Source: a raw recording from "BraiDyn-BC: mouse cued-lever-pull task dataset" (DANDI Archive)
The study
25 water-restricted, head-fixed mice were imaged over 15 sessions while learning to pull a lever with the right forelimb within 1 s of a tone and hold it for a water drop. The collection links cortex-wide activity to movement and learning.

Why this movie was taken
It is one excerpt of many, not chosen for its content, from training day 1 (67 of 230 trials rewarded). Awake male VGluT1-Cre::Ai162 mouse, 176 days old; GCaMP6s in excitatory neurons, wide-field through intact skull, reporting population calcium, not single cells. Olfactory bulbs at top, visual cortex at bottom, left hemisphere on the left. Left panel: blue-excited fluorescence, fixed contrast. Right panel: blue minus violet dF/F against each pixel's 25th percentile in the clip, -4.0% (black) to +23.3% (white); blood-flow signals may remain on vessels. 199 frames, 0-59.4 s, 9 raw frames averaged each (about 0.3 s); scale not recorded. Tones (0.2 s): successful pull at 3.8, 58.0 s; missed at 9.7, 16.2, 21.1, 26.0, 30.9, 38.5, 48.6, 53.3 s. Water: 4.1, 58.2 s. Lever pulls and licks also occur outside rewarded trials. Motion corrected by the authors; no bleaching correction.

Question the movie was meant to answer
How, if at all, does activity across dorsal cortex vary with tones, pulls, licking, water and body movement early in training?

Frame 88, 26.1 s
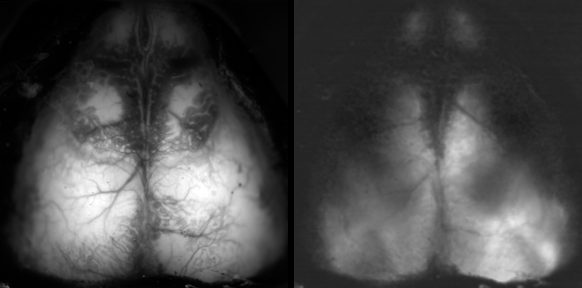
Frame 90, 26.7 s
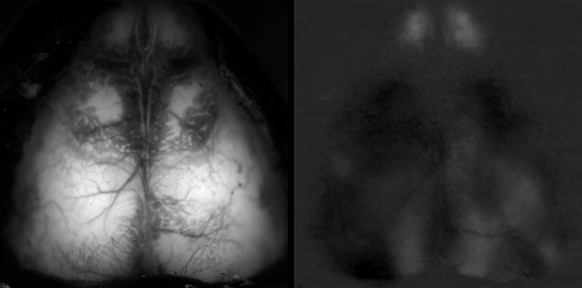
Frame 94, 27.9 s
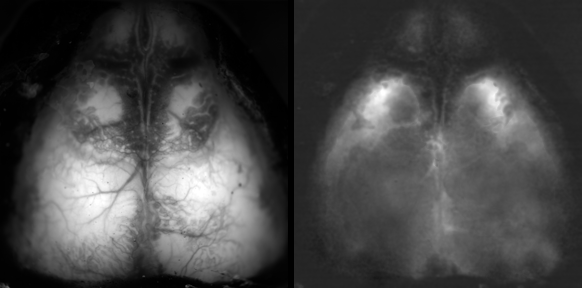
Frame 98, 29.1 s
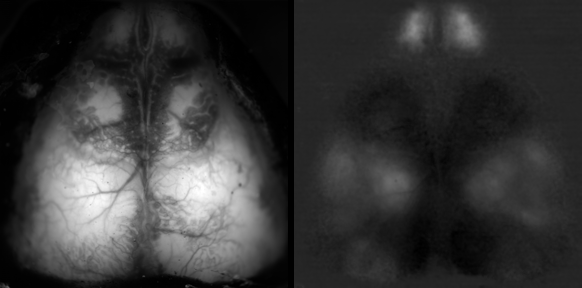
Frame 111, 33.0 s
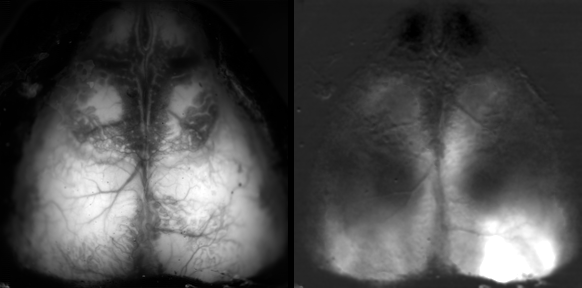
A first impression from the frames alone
Large bilateral frontal bursts with no recorded lick or pull, two while the mouse is almost still. Frontal cortex fires strongly at 20.7-21.0, 24.6 and 51.6-51.9 s, and the 51.9 s map resembles those at the recorded actions of 41.1 and 58.2 s. The sensors register no contact. At 51.9 s the midline vessel signal is weak, which argues against simple residue. The lateral strip is also recruited, more on the right, as an unrecorded whisker or jaw movement could do. Planning without action, suppressed movement, or abnormal synchronous events reported in some GCaMP6 lines are alternatives.

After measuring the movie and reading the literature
Frontal bursts without a recorded lick or pull
In one minute of recording, a mouse learning to pull a lever showed three bursts of frontal-cortex activity that look like those at its licks and pulls although no lick or pull was recorded, and only the unviewed video could tell whether it made a small movement or none.

What decides the cause could not be examined: video, analog lever position, muscle and field potential. The claim is therefore about three events in one minute of one mouse.

Seen: frontal cortex fires on both sides with nothing registered at spout or lever. Of 15 frontal peaks above 6%, 7 are more than 0.9 s from contact, and 3 of those 7 (21.0, 24.6, 51.9 s) carry the map of the contact bursts (r 0.93, 0.88, 0.85; 94th-98th percentile of frames). They reach 21.8, 9.9 and 14.9%, against 10.9-22.3% at contact bursts. They are in the uncorrected blue images, with no shift, repeated frames or meaningful saturation.

Could processing have made them? Violet subtraction, the percentile baseline and display scaling could not, since raw blue shows them. Averaging to 0.3 s could hide sub-200 ms discharges, the 2 s load average hides brief movement, and the event list keeps only thresholded contacts, so "without action" is partly a product of the excerpt.

Counter-evidence. Hindlimb-area activity after the three bursts is ordinary (50th, 56th, 79th percentile), unlike three contact bursts (88th-90th). Several real licks barely engage this area. In the same mouse it does not repeat clearly: day 5 has none beyond 0.9 s, and the one day-2 peak matches that day's contact map at only 0.29. One other mouse has three matching events, one just before a pull; the other two movies do not support it. The right-sided bias fails, and low load does not prove stillness.

The midline-vessel signal rises at lick-related peaks (median 4.9%, n=23) but stays at background at the three bursts (1.5, 0.2, 0.2%). All contactless peaks (n=8) differ from licks (p=0.0005), though two fall in the lick range and two lick peaks are low. This is post hoc. It makes a missed lick less likely but does not separate another movement from none.

Best explanation, about 60% and inferred: a small movement below the sensors. The lick sensor needs tongue contact and a pull needs 1 mm; the authors see forepaw and nose movement before pulls. A plan without movement is about 28% (PMC8285666). Abnormal discharge is about 5%: place and size fit PMC5604087, but the bursts are no narrower than action bursts and the source reports none.

PMC9671502, opened, is nearest: wide-field activity around lever pulls and frequent spontaneous movements. What remains new is small: single contactless bursts with the size and map of actions, cause untested.

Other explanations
1. Preparation or an aborted action without movement (about 28%). For: weak hindlimb follow-up, low load at two of three bursts, and PMC8285666 reports ALM activity in trials without jaw movement. Against: the 21.0 s burst is as large as the largest action burst, and no action follows within about 1.5 s in any of the three.
2. A lick that missed the spout (within the 60%, not favoured). The midline-vessel rise relative to flanking cortex at frontal peaks is 1.5, 0.2, 0.2% at the three bursts, which is background (far-from-contact median 0.6, 90th percentile 2.3). Lick peaks: median 4.9%, range 1.2-8.2, n=23, 3 clips. All contactless peaks: n=8, median 0.85, p=0.0005; this clip only 6 vs 7, p=0.008. Against: post hoc; events treated as independent; lick peaks at 41.1 s (2.1) and day-5 48.6 s (1.2) are low; contactless peaks at 46.8 s (4.1) and day-2 19.2 s (2.5) are in the lick range. One lick event at 0.0 s (day 2, value 0.0, clip start) was left out of the test in a check. Pull-only peaks are 2.0, 2.1, 5.0 (n=3), above the three bursts, so "pull-like" is not shown.
3. Aberrant GCaMP6 discharge (about 5%). For: bilateral, anterolateral, two over 10% dF/F, the place and size in PMC5604087, and the weak follow-up. Against: same width as contact bursts (n=3 vs 8, p=0.50, little power), same map, and the source reports none in these animals.
4. Haemodynamic residue, image motion or display (about 2%). Against: in raw blue, no shift, vessel at background.
5. Tone response (under 3%). Against: 20.7 s precedes the 21.1 s tone, and 24.6 and 51.9 s are 1.4 s before a tone.

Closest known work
Nearest opened: PMC9671502 (passages): wide-field imaging with self-initiated lever pulls and video-tracked spontaneous paw movements and licks; activity precedes both, and rewarded pulls are 3-7% of movements. Left as new: only that single contactless bursts reach action size and share the action map in this dataset.
- PMC12307678 (opened, passages): same data; movement and cortex covary; no aberrant events; contactless bursts not described.
- PMC7332290 (opened, passages): ALM wide-field signal covaries with video tongue movement; group averages.
- PMC8285666 (opened, passages): ALM activity kept in trials without jaw movement; trained, cued delayed licking.
- PMC5604087 (opened, passages): bilateral anterolateral epileptiform flashes in some GCaMP6 lines; Slc17a7-Cre;Ai95 none, Slc17a7;Camk2a;Ai93 1 of 5; Ai162 not in the passages seen.
- PMC6768091 (Musall 2019): not openable, recalled only.
- PMC10255067: abstract only.

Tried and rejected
- Right-dominant lateral recruitment at 51.9 s: reverses slightly after baseline subtraction.
- Load sensor as proof of stillness: low during some known contacts.
- "Widespread activation follows" as evidence of movement: at chance for 21.0 and 24.6 s, 79th percentile for 51.9 s.
- "Vessel signal like pull-only events": too few matched pull-only bursts (n=3), and they are higher.
- "Repeats in 4 of 5 movies": reduced to 1 of 5 once each movie's own contact map is required.
- Peaks at 30.3, 39.9, 46.8, 48.6 s as further cases: weaker map match (0.56-0.80).
- Epileptiform width test: no narrow cluster, but 0.3 s frames are too slow.
- Searches on Ai162 epileptiform activity, sagittal-sinus signal with licking, and motor-cortex activity without movement gave no direct match.

